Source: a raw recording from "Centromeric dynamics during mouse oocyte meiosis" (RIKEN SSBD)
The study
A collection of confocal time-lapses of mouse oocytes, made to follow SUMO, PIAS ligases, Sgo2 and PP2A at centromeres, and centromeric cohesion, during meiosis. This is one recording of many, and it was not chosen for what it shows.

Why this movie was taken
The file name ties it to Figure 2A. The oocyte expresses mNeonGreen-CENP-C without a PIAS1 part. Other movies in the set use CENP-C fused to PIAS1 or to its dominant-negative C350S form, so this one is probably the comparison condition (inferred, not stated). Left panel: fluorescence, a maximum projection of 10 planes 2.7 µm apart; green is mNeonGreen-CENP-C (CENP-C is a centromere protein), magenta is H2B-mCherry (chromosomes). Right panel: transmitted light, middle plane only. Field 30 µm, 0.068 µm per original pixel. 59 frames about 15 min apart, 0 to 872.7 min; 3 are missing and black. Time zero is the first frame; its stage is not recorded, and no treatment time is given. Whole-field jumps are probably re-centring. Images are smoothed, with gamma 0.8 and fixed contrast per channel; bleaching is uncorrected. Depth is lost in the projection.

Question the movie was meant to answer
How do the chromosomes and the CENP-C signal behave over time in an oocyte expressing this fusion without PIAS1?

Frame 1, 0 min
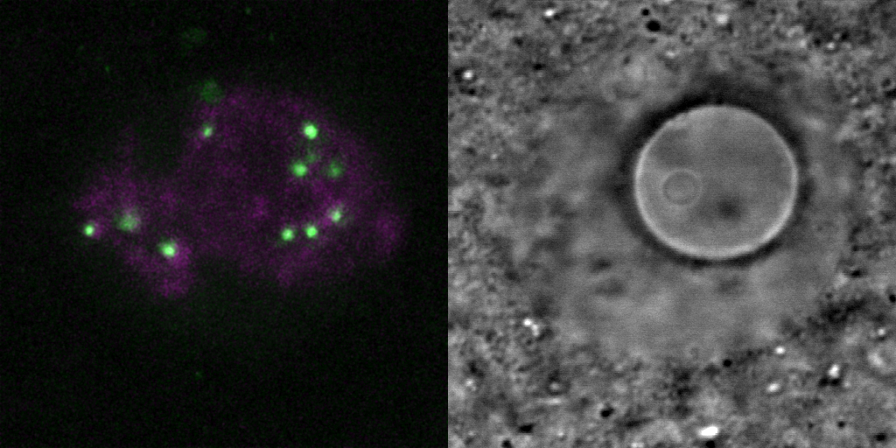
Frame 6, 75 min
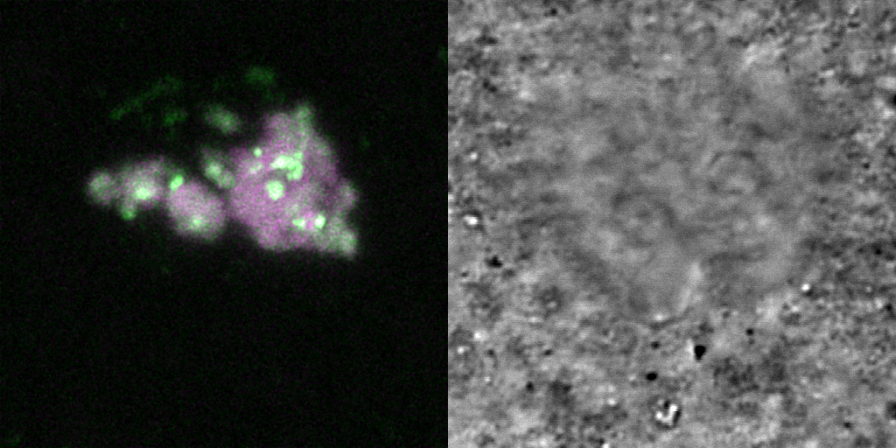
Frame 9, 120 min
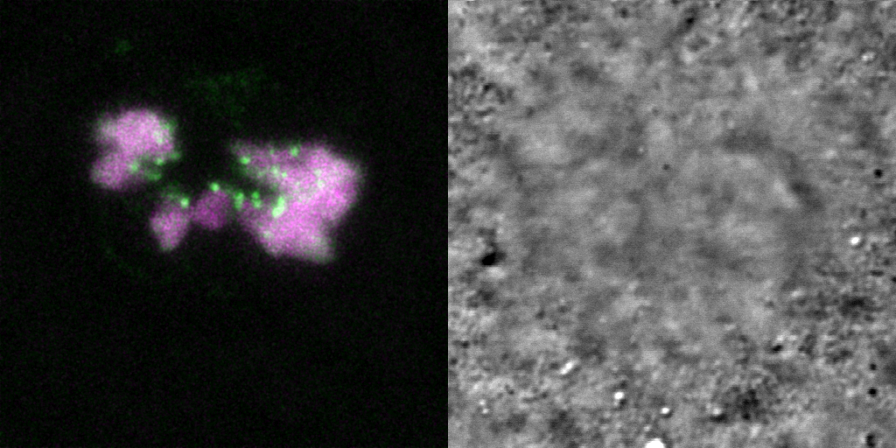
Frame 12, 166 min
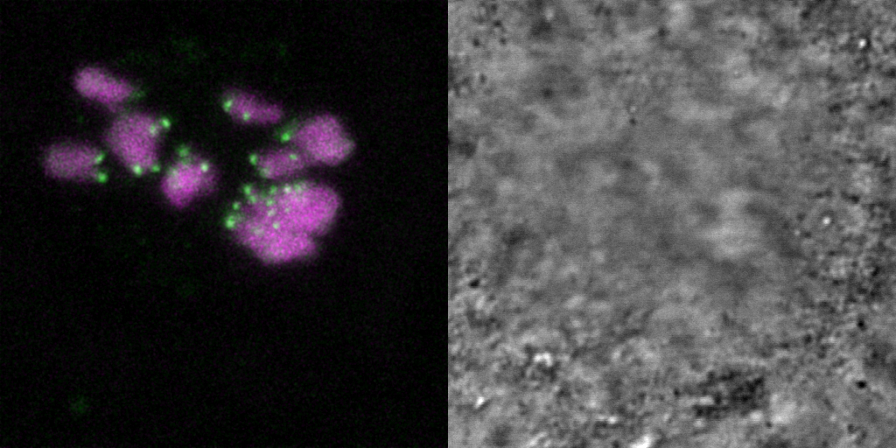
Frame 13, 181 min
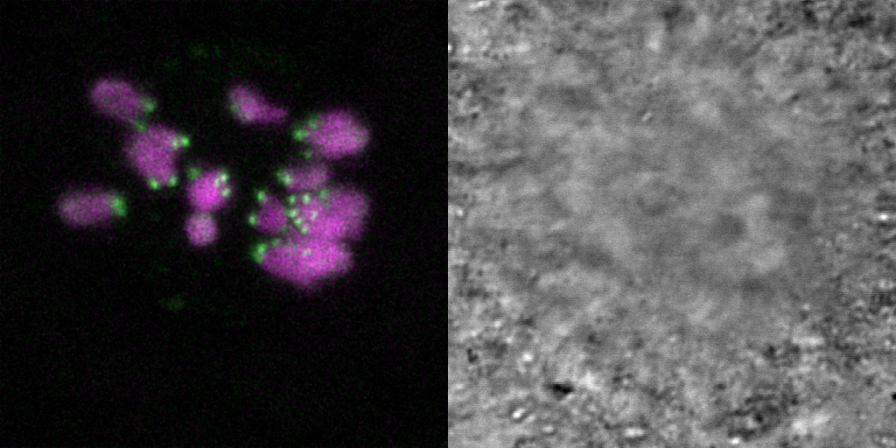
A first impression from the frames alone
A second, non-centromeric CENP-C pool follows the path expected of MTOCs. Seen: a diffuse CENP-C patch at the nuclear edge (0-45 min) spreads into streaks at envelope breakdown (60-75 min), gathers into a bar (271-391 min), and ends as arcs, a broken ring and a crescent at one end of the granule-poor zone (632-873 min). Established: acentriolar MTOCs of other mouse oocytes stretch, fragment and regroup into poles in this order (PMC4501430). Inference: the fusion binds or accumulates on pole material. This would be a location not expected from CENP-C's centromere role, or a result of overexpression.

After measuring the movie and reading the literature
Tagged centromere protein signal at oocyte spindle ends
In one mouse egg cell, the green channel that reports a tagged centromere protein also shows faint structures that begin at the edge of the nucleus and later lie at both ends of the cell-division spindle, and a weaker patch is seen at one spindle end in one of five other recordings.

The deciding tests are missing: no MTOC or tubulin marker, no uninjected or mNeonGreen-only oocyte and no endogenous CENP-C stain. What follows is location; cause and mechanism are untested.

CENP-C is expected at centromeres. In this oocyte the green channel also shows a weaker structure away from chromatin: a patch at the nuclear edge, scattered streaks around envelope breakdown, a bar beside the chromosomes at about 270-390 min, and arcs, a broken ring and a crescent late on. The main structures have mean green contrasts of 12-21 with red 11-16% of that, so they are not displaced chromatin. The detector fires in 50 of 56 usable frames, an upper figure because late objects include noise.

The first reader placed the late signal at one end. There are signals on both sides of the chromosomes, the cortical one weaker. In the four frames with readable fibres (45-48) the line joining them lies 6-15 degrees from the fibre axis; in five later frames fibres are too poorly resolved, and two of those disagree by 55-66 degrees. Objects were picked by hand without a random-position null. The arrangement supports spindle poles, and the route resembles that of Cep192-marked MTOCs (PMC4501430). Continuity across frames 31-41 is inferred; an end-on spindle would explain the gap. Projection cannot create a structure lasting many frames, but it can change its apparent shape.

One of five other movies repeats it, weakly: CENP-C L19, segmented in six frames, 14-18 µm from the chromosomes and 1-12 degrees from a low-coherence estimate of its bivalent axis. Red there is not always low, reaching 5.7 against 6.9 green in frame 24. CENP-C L2 and L7 and both PIAS1 fusions do not show it convincingly. Missing frames, the small field, another construct and background weaken these negatives, but they do not support generality.

The best reading is that a little expressed fusion sits on pole material in this oocyte and perhaps in L19. Autofluorescence, trapped tag and membrane remain possible. No anaphase by 873 min suggests this oocyte may be unusual; elsewhere mNeonGreen-CENP-C was described at kinetochores and was harmless to segregation (PMC13679647).

The source paper was not readable. The nearest precedent opened is CENP-V on oocyte MTOCs and poles (PMC8586017). What is left as new is CENP-C itself, unproven and less likely than not a property of the native protein.

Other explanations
1. Autofluorescence, or trapping of tagged or degraded protein, in pole-associated material: about 25%. For: no control; one strong case; some red in the L19 patch. Against: little red in the main structures; arc shapes on both sides of the plate.
2. Membrane (envelope/ER remnants) or cytoplasmic aggregates at the spindle ends: about 15%. For: starts at the nuclear edge. Against: compact bar, then opposed signals along the fibres in frames 45-48.
3. H2B/chromatin fragments or crosstalk: under 3% for the main movie; less firmly excluded for L19 frames 18-24. L7 frame 2 streaks do coincide with red chromatin and were not counted.
4. Projection, focus or smoothing artefact: under 3% for existence; the structures last many frames. Projection could distort shape: a bar, ring or arc may be a tilted view of one object, and depth and true pole position are lost.
5. Overexpression versus a physiological pool: cannot be separated; overexpression favoured.
Rivals overlap and need not sum to one.

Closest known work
PMC8586017, opened, nearest for kind: CENP-V-GFP in mouse oocytes at chromosomes, gamma-tubulin-positive MTOCs, spindle and poles. Different protein, which binds microtubules and coats the spindle. Left as new: the case of CENP-C, if it is the fusion.
PMC4501430, opened, nearest for path: Cep192-marked MTOCs stretch on the envelope, fragment and regroup into poles. No CENP-C statement in the passages read.
PMC13679647, opened, same reporter: mNeonGreen-CENP-C from mRNA in mouse oocytes localized to kinetochores; overexpression alone caused no alignment or segregation defect. No pole pool in the passages read; its videos were not viewed.
PMC7868151, opened: CENP-C immunization; nothing on poles in the passages returned.
Not opened, abstracts only: PMC10156168 and PMC11634037 (CENP-C recruits PLK-1 in C. elegans); PMC4319955 (PLK1 on mouse oocyte MTOCs, then kinetochores), a possible route only; PMC7979751 (CENP-E and centrosome integrity).

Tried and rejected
H2B bleed-through as the source of the main structures: rejected. L7 early streaks as a repeat: rejected, red chromatin is there too. Low-contrast objects in L2 and L7 (3.4-5.8): not counted, diffuse texture. L23 flagged frames: high background and lost position, not counted. L19 frame 49: isolated, not counted. L19 frame 23 second object at the field edge (333, 2): possibly the opposite pole, not tested. Fibre-axis test on frames 49-59: coherence too low. Bivalent-axis test in the main movie: low coherence, inconsistent angles. L19 peaks in a check are local maxima at chosen positions, so biased upward; the segmented mean contrasts are 4.5-8.4. Absolute intensities across movies: not compared, contrast is set per movie.

